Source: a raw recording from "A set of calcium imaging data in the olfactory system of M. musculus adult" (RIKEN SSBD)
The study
In vivo two-photon GCaMP imaging of adult mouse sensory neuron cell bodies, their axon terminals in glomeruli, and mitral/tufted cells, comparing activity during nasal airflow and during odors at several dilutions.

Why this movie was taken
It is one of a series pairing odor dilutions with periodic or continuous airflow. Here the odor is amyl acetate 1:100000, with one artificial sniff per 0.6 s (both inferred from labels; sniff timing also from the series' signals). The signal is from mitral/tufted cells, inferred to be dendrites in glomeruli; GCaMP variant not recorded. Both panels show the same 509 x 24 µm strip. Top: fluorescence. Bottom: dF/F against the 41-46 s mean (black none, red +30%, yellow +80%, white +150% or more, blue -25%, cyan -50%), blurred 4 µm, detector offset not subtracted. There are 188 frames 0.106 s apart, each averaging 3 scans, covering 41.0-60.8 s of a 315 s recording. Odor onset, first of six, is inferred at about 48 s; no stimulus or breathing trace exists. No motion or bleaching correction.

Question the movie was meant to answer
How, if at all, does mitral/tufted calcium signal vary along the strip and over time with sniff-like airflow and this dilute odor?

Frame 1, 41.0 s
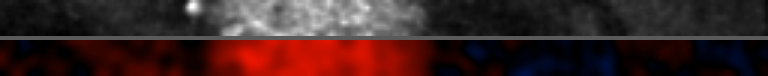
The dendritic tufts of mitral and tufted cells in one glomerular territory already hold raised calcium, about 7 s before the inferred odor onset. GCaMP there reads roughly 25% above its 41-46 s mean, while the flanking neuropil stays within a few percent of its own mean.

In the olfactory bulb, sensory neurons expressing the same receptor converge on a glomerulus and release glutamate onto these tufts. Depolarization then opens calcium channels and NMDA receptors, and local interneurons and external tufted cells shape the response. From other work, airflow alone drives sensory axons in about half of glomeruli and mitral dendrites in still more [PMC13116878], because many sensory neurons respond to mechanical force as well as to odor. The experiment asks whether dilute amyl acetate adds to, or reshapes, any rhythm set by artificial sniffs every 0.6 s.

The active territory spans about 140-150 µm, nearly twice the median mouse glomerulus [78 µm, PMC12686850], so it is either a large glomerulus or two adjoining ones. Calcium is raised across nearly all of it, as expected if the tufts share input and are electrically coupled. A compact bright body at its border, perhaps a soma, shows no matching rise, so brightness alone does not mean activity. The elevation is probably a sniff-driven peak, but a spontaneous burst would look the same in one frame; the next frames should show whether it recurs at the sniff interval.

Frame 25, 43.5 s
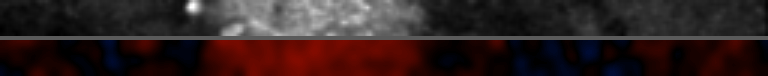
The mitral/tufted tufts are cycling between calcium influx and clearance before the inferred odor onset, so the elevation at 41.0 s was a peak, not a sustained state. GCaMP across the territory peaks again at 41.6, 42.3, 42.8 and 43.4 s, at +22% to +27%, and falls to about -30% between peaks. It stands about 13% above the mean now, just past the latest peak. Each cycle lasts 0.6 s, rising within about 0.2 s and falling over the remaining 0.4 s. A companion recording of this field under continuous airflow lacks the rhythm, which strongly supports sniff-locked drive.

Probably each airflow pulse triggers glutamate release from the sensory axons; afterwards pumps and buffers lower calcium, while the sensor's own decay slows the visible fall. The whole territory swings together, consistent with shared input and coupling. A thin process within it, probably a dendrite, brightens and fades too, while the compact body at the border stays steady, arguging against tissue movement. The neuropil to its left swings in the same phase by only about 5-10%. Darker neuropil lying closer to the territory changes less, so scattered light does not explain it and weak sniff drive of its own is likely.

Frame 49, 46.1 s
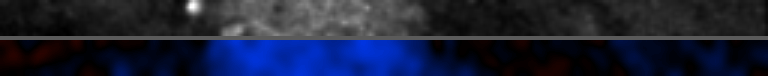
The mitral/tufted tufts keep cycling between calcium entry and clearance, with odor onset still about 2 s away by inference. GCaMP peaks at 44.1, 44.6, 45.2 and 45.8 s (+23% to +28%) and reaches troughs of about -25% to -30% at 43.8, 44.4, 45.0 and 45.6 s. It is about 17% below its mean now, on the next fall. The peaks are evenly spaced at 0.6 s, each rising within about 0.2 s and falling more slowly, as expected of sniff-locked drive.

Probably each airflow pulse triggers a brief glutamate volley, and calcium clears before the next. Peak height changes little, so there is no clear adaptation or facilitation. The territory still swings together, while the compact border body stays steady.

A faint process farther right, close to another territory's oblique border, rises by about 5% whenever the tufts are low. Its opposite-phase rhythm is small but repeats at each trough, and it may have sniff-timed input of its own. The compact body holds its position, so sideways tissue movement is an unlikely cause, although local movement in depth remains possible.

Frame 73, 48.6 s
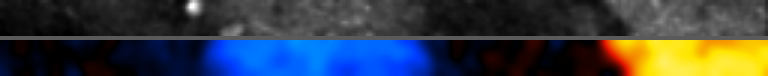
The tufts of a second glomerular territory, at the right end of the strip, have abruptly taken in calcium, most likely because amyl acetate has reached their sensory axons. GCaMP there is at its mean at 48.5 s and about 85% above it at 48.6 s, just after the inferred odor onset. Probably one odor-laden sniff triggered strong glutamate release from neurons whose receptor is sensitive enough for this dilution. The rise fills about 100 µm, to the end of the strip, and stops sharply at an oblique border already faintly visible at rest, as expected of one glomerulus rather than spreading scatter or a brightness shift.

The first territory keeps its sniff-like rhythm: peaks of +20% to +24% at 46.4, 47.0, 47.6 and 48.2 s, and troughs of about -30% between them and again now. The matching troughs show no clear added excitation or inhibition from odor yet. Whether the new response is sustained or pulses with another phase remains open.

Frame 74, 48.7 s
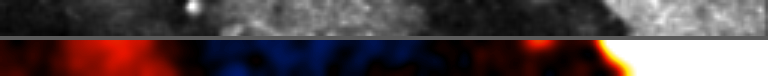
The right-hand glomerulus's tufts are still loading calcium steeply: GCaMP passes from about +85% to at least +150%, where the scale saturates, within 0.1 s. Strong, probably odor-evoked glutamate release is likely still outpacing clearance, and the response still stops at the same oblique border.

A third territory, roughly 70 µm wide near the left end, has now risen to about +25% from near its mean. Because the first territory is still slightly below its own mean, scattered light from it cannot explain this rise, so the left neuropil has its own input. Its later start could reflect a less sensitive receptor, but one frame cannot separate odor from sniff drive.

The first territory recovers from about -32% to -4%, consistent with its usual fast upswing. The right-hand response therefore began during its trough, perhaps because sensitive axons fire earlier in a sniff. A small spot lying 30-50 µm outside the right glomerulus's border also rises by about 20%, possibly a process or small cell.

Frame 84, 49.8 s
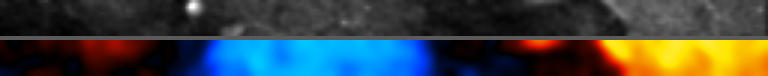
The odor responses come in two pulses, one per sniff, and the first territory's tufts are suppressed during both. The right glomerulus peaks at 48.8 s beyond the +150% scale, falls to about +105% by 49.2 s, returns to an equally bright peak at 49.4 s and drops to about +73% now. Its calcium never clears fully between pulses. The left territory reaches about +125% at 49.0 s, together with a rounded, roughly 15-20 µm profile, perhaps a tufted-cell soma. It then falls to about +36%, manages only +50% at 49.5 s and fades to +13%. The spot outside the right glomerulus stays 25-40% high with little pulsing.

The first territory keeps its timing, but its peaks at 48.8 and 49.5 s reach only -2% and -5%, against +20-28% before odor, and its troughs deepen to about -43%. Sampling every 0.1 s makes missed peaks unlikely, and the steady border body argues against a general brightness loss. In a companion recording under continuous airflow, the flanking responses also arrive as two pulses 0.6 s apart, and this territory dips about 15% with each. The pulsing may therefore partly reflect odor delivery, and suppression does not require sniff pulses. Active glomeruli may recruit GABAergic interneurons that inhibit it. Reduced sensory input is at least as plausible: elsewhere, suppressed mitral/tufted calcium was nearly always matched by reduced glutamate [PMC8059884].

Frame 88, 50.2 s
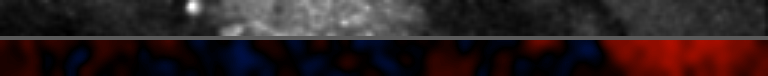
The first territory's tufts have taken in calcium at full strength again, so their suppression after odor onset lasted only two sniff cycles. GCaMP climbs from about -43% to +25% within roughly 0.2 s, then falls back to its mean by 50.2 s. That matches the pre-odor peaks and their fast-rise, slower-fall shape. A thin process inside brightens and dims too, while the border body stays steady. Any interneuron inhibition has probably relaxed, or sensory drive has recovered.

The odor-responsive tufts are meanwhile clearing calcium. The right glomerulus declines steadily from about +73% to +15%, with no re-rise even though its last recovery, at 49.4 s, predicted a pulse near 50.0 s. The left territory settles near its mean. Because the first territory's rhythm continues, airflow has probably not stopped; odor departure, receptor adaptation or inhibition could each explain the fading. The right glomerulus's two pulses were equally bright, which makes odor departure the simpler reading. The recovery coinciding with this decline links the suppression to the odor, but does not show whether cross-glomerular inhibition or weaker sensory input caused it.

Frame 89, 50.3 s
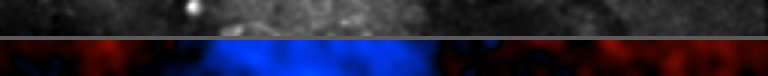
The first territory's tufts are clearing calcium together, on the downstroke of a sniff-like cycle. GCaMP drops from its mean to about -21% in a single 0.1 s step, across nearly the whole territory, and stops at its borders. The border body stays bright, which argues against a focus shift. The excitatory volley has probably ended, leaving pumps and buffers to lower calcium; interneuron inhibition may hasten the fall, but ordinary clearance could suffice. The latest peak, near 50.0 s, falls where 0.6 s repeats from 45.2 s predict, so the odor has not obviously shifted the rhythm's timing. The fall, at most about 20% per 0.1 s, remains slower than the preceding rise, which gained 30-40% per 0.1 s.

The right glomerulus also drops, from about +15% to +8%, continuing its return toward baseline after the odor response. The left territory stays near its mean; its small high patch is no larger than flicker.

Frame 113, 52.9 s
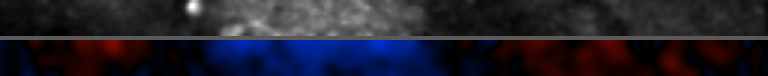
The first territory's tufts have resumed full sniff-like calcium cycles, with no sign of lasting suppression from the odor. GCaMP peaks at +22% to +25% at 50.6, 51.2, 51.8 and 52.4 s, with troughs of about -26% to -32% between. All peaks fall where 0.6 s repeats from 45.2 s predict, so pre-odor timing and amplitude are preserved. The current -10% is an upswing from a trough at 52.8 s, probably as a new glutamate volley begins.

The right glomerulus settles near its mean, but its tufts take in calcium three more times: to about +15% at 51.3 s, +20% at 52.0 s and +12% near 52.7 s. Each rise respects the oblique border and follows the first territory's peak by roughly 0.1-0.2 s, so it has its own drive. The 0.6-0.7 s spacing suggests that sniffs time residual odor input or excitability. Similar small rises also occur under continuous airflow in the companion recording, so sniffs need not generate them.

The middle of the left territory stays about 10-20% high until 51.9 s, longer than flicker would last. Its tufts probably retain slight residual activity for about 2 s after the main response.

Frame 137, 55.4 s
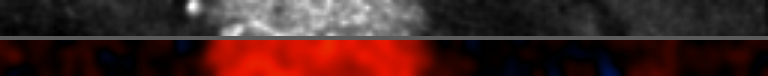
The first territory's tufts still follow the sniff rhythm, about 7 s after the inferred odor onset. GCaMP completes four more cycles, peaking at +21% to +25% at 53.0, 53.6, 54.2 and 54.8 s and falling to about -26% to -32% between, then climbs to about +27% now. Each cycle rises within about 0.2 s and falls over roughly 0.4 s. The peaks keep to 0.6 s repeats from 45.2 s, leaving no sign that the odor shifted timing or peak height. Probably each airflow pulse still brings a similar glutamate volley.

The right glomerulus stays within roughly 10% of its mean, so the larger calcium rises that ended near 52.7 s do not recur, and the odor response has probably ended there. It still dips by about 6-7% near 54.0 and 54.6 s, around the first territory's troughs. The left territory's residual patch fades, leaving swings of about 5% in phase with the first territory. Airflow therefore probably drives all three territories, but one of them far more strongly, as expected if sniff sensitivity differs between glomeruli.

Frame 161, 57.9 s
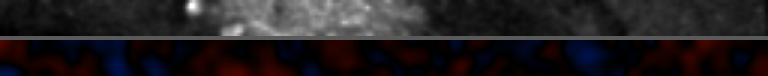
The first territory's tufts are still cycling with the sniff rhythm, and the near-blank state now is a passage through their mean, not silence. GCaMP completes four cycles, peaking at about +19% to +22% at 55.9, 56.6, 57.2 and 57.7 s and falling to between -23% and -31% between peaks, with the current sample on the downstroke. Each rise takes about 0.2 s and each fall about 0.4 s. Probably each glutamate volley still ends before pumps clear the calcium, with no lasting odor effect on timing or depth. The steady border body again argues against movement.

The flanks are weakly driven too: the left territory dips about 5-8% in each trough. The right glomerulus swings even less, but it is still slightly high near 56.2 s when the first territory has already fallen, and it stays low as the next rise begins. That repeated lag of about 0.1 s suggests later sniff drive there. These changes barely exceed flicker in any one cycle, but their recurrence fits a graded difference in sniff sensitivity.

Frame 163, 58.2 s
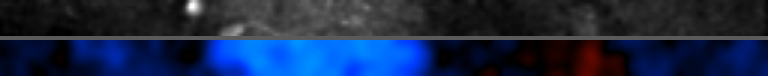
The first territory's tufts are completing a sniff-cycle downstroke, confirming that the near-mean state at 57.9 s was a passage and not silence. GCaMP falls to about -20% in the first 0.1 s and about -33% in the next, so clearance slows as it approaches the usual trough depth. This fits pumps and buffers working after the glutamate volley, filtered by the sensor's decay. The trough comes about 0.4 s after the last peak, so the rhythm keeps its pre-odor timing. The thin process dims with the territory, while the border body stays bright.

The left territory and right glomerulus dip only about 5-10%, consistent with weak shared sniff drive. The faint process beside the right glomerulus's border, distinct from the odor-responsive spot farther out, moves the other way, from about -5% to +10%. It has risen in nearly every earlier trough and lacks this rhythm under continuous airflow in the companion recording, so the timing is real. It may have its own, later-phased input; sideways movement is unlikely because the border body does not shift, but local movement in depth could mimic it.

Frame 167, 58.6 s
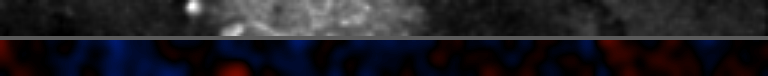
The first territory's tufts complete another full sniff cycle: they load calcium quickly, then begin clearing at once. GCaMP rises from about -33% through roughly -7% to +24% at 58.4 s, where 0.6 s repeats from 45.2 s predict a peak, then eases to about +17% and returns to its mean now. Probably one glutamate volley drives the rise within 0.2 s and pumps and buffers take over, so timing and height remain as before odor. Midway through the rise the lower part leads the upper; line-by-line scanning could produce this, so it need not be calcium spreading.

The elongated process at the territory's lower left border still reads about +10% while the tufts reach their mean. Its resting level has crept up since the 41-46 s reference, and it swings about two-thirds as far as the tufts in almost the same phase, so this needs no slower clearance. The faint process beside the right glomerulus fades from about +8% to just below its mean over about 0.3 s, continuing its opposite-phase rhythm.

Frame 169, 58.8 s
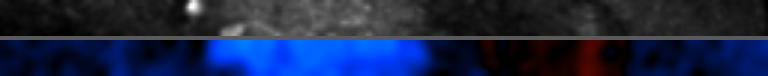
The first territory's tufts finish clearing calcium from the volley that peaked at 58.4 s. GCaMP falls from near its mean to about -21% in the first 0.1 s, then more slowly to roughly -28%. That repeats the decelerating downstroke and trough seen at 58.2 s, one 0.6 s cycle earlier, so the sniff rhythm keeps its pre-odor depth and timing. The elongated process at the lower left border falls at nearly the same time, but only to about -14%, as expected from its smaller calcium swing and raised resting level.

The faint process beside the right glomerulus rises again to nearly +10%, 0.6 s after its last rise and again in the first territory's trough. This recurrence favors a later-phased sniff input, although rhythmic movement in depth could mimic it. The left territory and right glomerulus again dip about 5-7%, as in the preceding cycle, which fits a weak shared rhythm although each dip is close to flicker.

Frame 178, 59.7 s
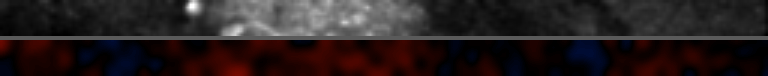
The first territory's tufts run through one full sniff cycle and into the next, loading calcium almost in a step and clearing it more gradually. GCaMP rises from about -28% to +24% at 59.0 s, falls through +12% and -9% to roughly -26% at 59.3 s, then returns to about +22% by 59.5 s and has eased to +6% now. Both peaks match 0.6 s repeats from 45.2 s, so glutamate volleys probably still arrive at their pre-odor timing and strength.

The elongated process at the lower left border stays slightly above its mean while the tufts fall below theirs, but it turns up and down almost together with them. Its raised resting level and smaller swing explain the offset better than slower clearance.

The right glomerulus is only about 3% high at 59.2 s, when the first territory is already below its mean, then dips at 59.3-59.4 s. The 56.2 s rise had the same phase, supporting a weak, later sniff response. The faint process beside it rises to about +8% in a third consecutive trough, so its rhythm persists, its cause unresolved.

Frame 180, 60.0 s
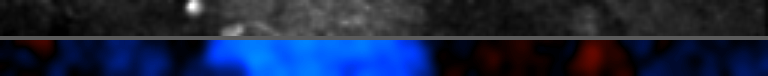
The first territory's tufts are clearing the calcium left by the volley that peaked near 59.6 s, and they reach their usual trough on schedule. GCaMP drops from about +6% to -16% in the first 0.1 s and to roughly -31% in the next. This downstroke slows only a little, less than at 58.2 or 58.8 s. Pumps and buffers probably still set its depth, about 12 s after the inferred odor onset. The elongated process at the lower left border falls in step but only to about -16%, in keeping with its smaller swing.

The faint process beside the right glomerulus climbs from about -3% to +10%, rising in the trough as it has in nearly every cycle. Chance is therefore unlikely; sideways movement is also unlikely because the border body holds still, but sniff-locked movement in depth could still produce it.

The left territory dips about 5-7% alongside the tufts, while the right glomerulus goes from slightly high to slightly low only by 60.0 s. Such a delay, seen in other cycles too, fits weak, later sniff drive in the right glomerulus, though a single dip remains close to flicker.

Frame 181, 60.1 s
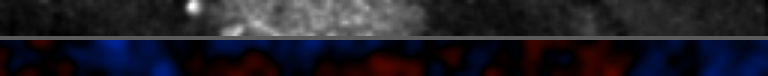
The first territory's tufts are taking in calcium again, probably as the next sniff's glutamate volley reaches them. GCaMP climbs from about -31% to its mean within 0.1 s, across the whole territory and only up to its borders. The step regains in one sample what the preceding downstroke needed nearly two to lose. The next peak is predicted near 60.2 s, so this upswing is on schedule and the odor still leaves no lasting mark on timing. The border body stays bright, arguing against a focus shift.

The lower tufts again lead, slightly above their mean while the upper ones are slightly below, as in the 58.4 s rise. Recurrence suggests a systematic cause; line-by-line scanning of a fast rise remains likelier than spreading calcium.

The left territory and right glomerulus stay about 4-6% low. For the right glomerulus this fits the later sniff drive seen in other cycles; the left usually moves in phase with the tufts, so its delay in this frame may be flicker. The faint process beside the right glomerulus begins to fade.

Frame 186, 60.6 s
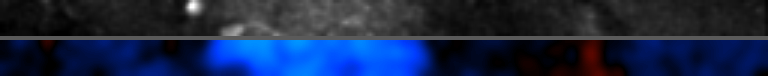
The first territory's tufts complete one more sniff cycle, loading calcium within about 0.2 s and clearing it over the next 0.4 s. GCaMP climbs from its mean to about +26% at 60.2 s, as 0.6 s repeats from 45.2 s predict, then falls roughly 12-20% per sample before slowing near -31%. Probably a brief glutamate volley ends and pumps and buffers take over. Amyl acetate therefore leaves no visible lasting change here, although it strongly and transiently drove the two flanking territories.

The elongated process at the lower left border peaks and troughs with the tufts, from about +22% to -15%. It remains above its mean at 60.4 s because its resting level has risen and its swing is smaller, not because it clearly clears more slowly.

The faint process beside the right glomerulus rises to about +8% in a fifth consecutive trough, so its opposite phase is consistent, but movement in depth remains possible. The left territory, low at 60.1 s, reaches its mean with the 60.2 s peak and dips about 7% afterwards. Darker neuropil nearer the active territory changes less, so weak in-phase sniff drive explains this better than scattered light.

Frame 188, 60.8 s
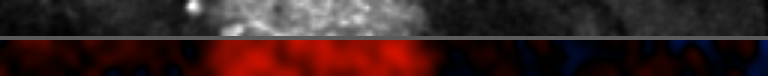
The first territory's tufts take in calcium once more, as the next sniff's glutamate volley probably arrives. GCaMP jumps from about -31% to +9% in the first 0.1 s and reaches about +20% in the next, so most of the rise comes early. It meets the peak that 0.6 s repeats from 45.2 s predict. The border body stays steady, and the thin process inside brightens with the tufts. The upper tufts are patchier and lower midway, a weak repeat of the lower-first pattern that line-by-line scanning could explain.

The faint process beside the right glomerulus falls from about +8% to near its mean as the tufts rise, keeping its opposite phase. The left territory goes from about -7% to +3% with the tufts, as expected of its weak in-phase sniff drive. The right glomerulus drifts back toward its mean slightly later.

Across this movie, the sniff rhythm persists strongly in one territory and weakly in its neighbors. The dilute odor probably caused the brief responses flanking it and suppressed it for two sniffs, without lasting change.

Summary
Sensory axons carrying one receptor type converge on a glomerulus and release glutamate onto mitral/tufted tufts. Calcium enters the tufts, pumps and buffers clear it, and GCaMP reports the balance with some lag. From 41.0 s, before the inferred odor onset, one roughly 140-150 µm territory cycled between about +25% and -30% every 0.6 s, rising within about 0.2 s and clearing over about 0.4 s. The left territory swung about 5% in phase with it, and the right glomerulus about 3%, some 0.1 s later.

At 48.6 s the right glomerulus loaded calcium abruptly, exceeding +150% by 48.7 s. The left territory exceeded +100% at 49.0 s. Both pulsed again near 49.4-49.5 s, then declined; by 50.2 s the left was near its mean and the right at about +15%. During these two pulses the first territory's peaks reached only -2% and -5% and its troughs deepened to -43%, but a full peak returned at 50.0 s. The right glomerulus showed three small later rises (51.3, 52.0 and 52.7 s), and the left stayed slightly raised until 51.9 s. The first territory's rhythm continued to 60.8 s with its original timing and height.

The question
The movie answers this largely. Mitral/tufted calcium differs along the strip: one territory follows the sniff rhythm strongly (41.0-60.8 s), while two flanking territories follow it weakly and respond strongly but briefly around the inferred odor onset (48.6-49.8 s). A companion recording of the field under continuous airflow lacks the rhythm, supporting airflow as its cause, yet keeps the two-pulse odor responses. The dilute odor probably recruited the flanking territories and suppressed the first for two sniffs, without lasting change to its timing or amplitude. Attribution remains inferential because there is no stimulus or breathing trace, only one odor onset, and no odor-free control. Percentages are approximate, since detector offset was not subtracted.

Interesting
1. The first territory lost two consecutive peaks while its neighbors responded, and it dipped about 15% with each odor pulse in the continuous-airflow companion. I am fairly confident of the suppression, but not its cause: interglomerular inhibition or reduced sensory input. In other work, suppressed mitral/tufted calcium was nearly always matched by reduced glutamate [PMC8059884]. Test: repeat trials imaging glutamate onto the tufts, with and without local GABA receptor blockade.

2. The odor responses ended after two pulses. The right glomerulus's second pulse matched its first, whereas the left territory's reached only about 40%. Two pulses 0.6 s apart also occur under continuous airflow, so a short or pulsed odor delivery could explain the ending and spacing; adaptation or presynaptic inhibition may add to the left's decline. Test: measure odor concentration at the nostril and image axon glutamate release alongside the tufts.

3. A faint process beside the right glomerulus's border rose in nearly every trough of the first territory, before and after odor, but not rhythmically under continuous airflow. It may receive later-phased sniff input. The steady border body makes sideways movement unlikely, but movement in depth could mimic it. Test: co-image a calcium-insensitive fluorophore, stop or retime the airflow, and trace the process to its glomerulus.

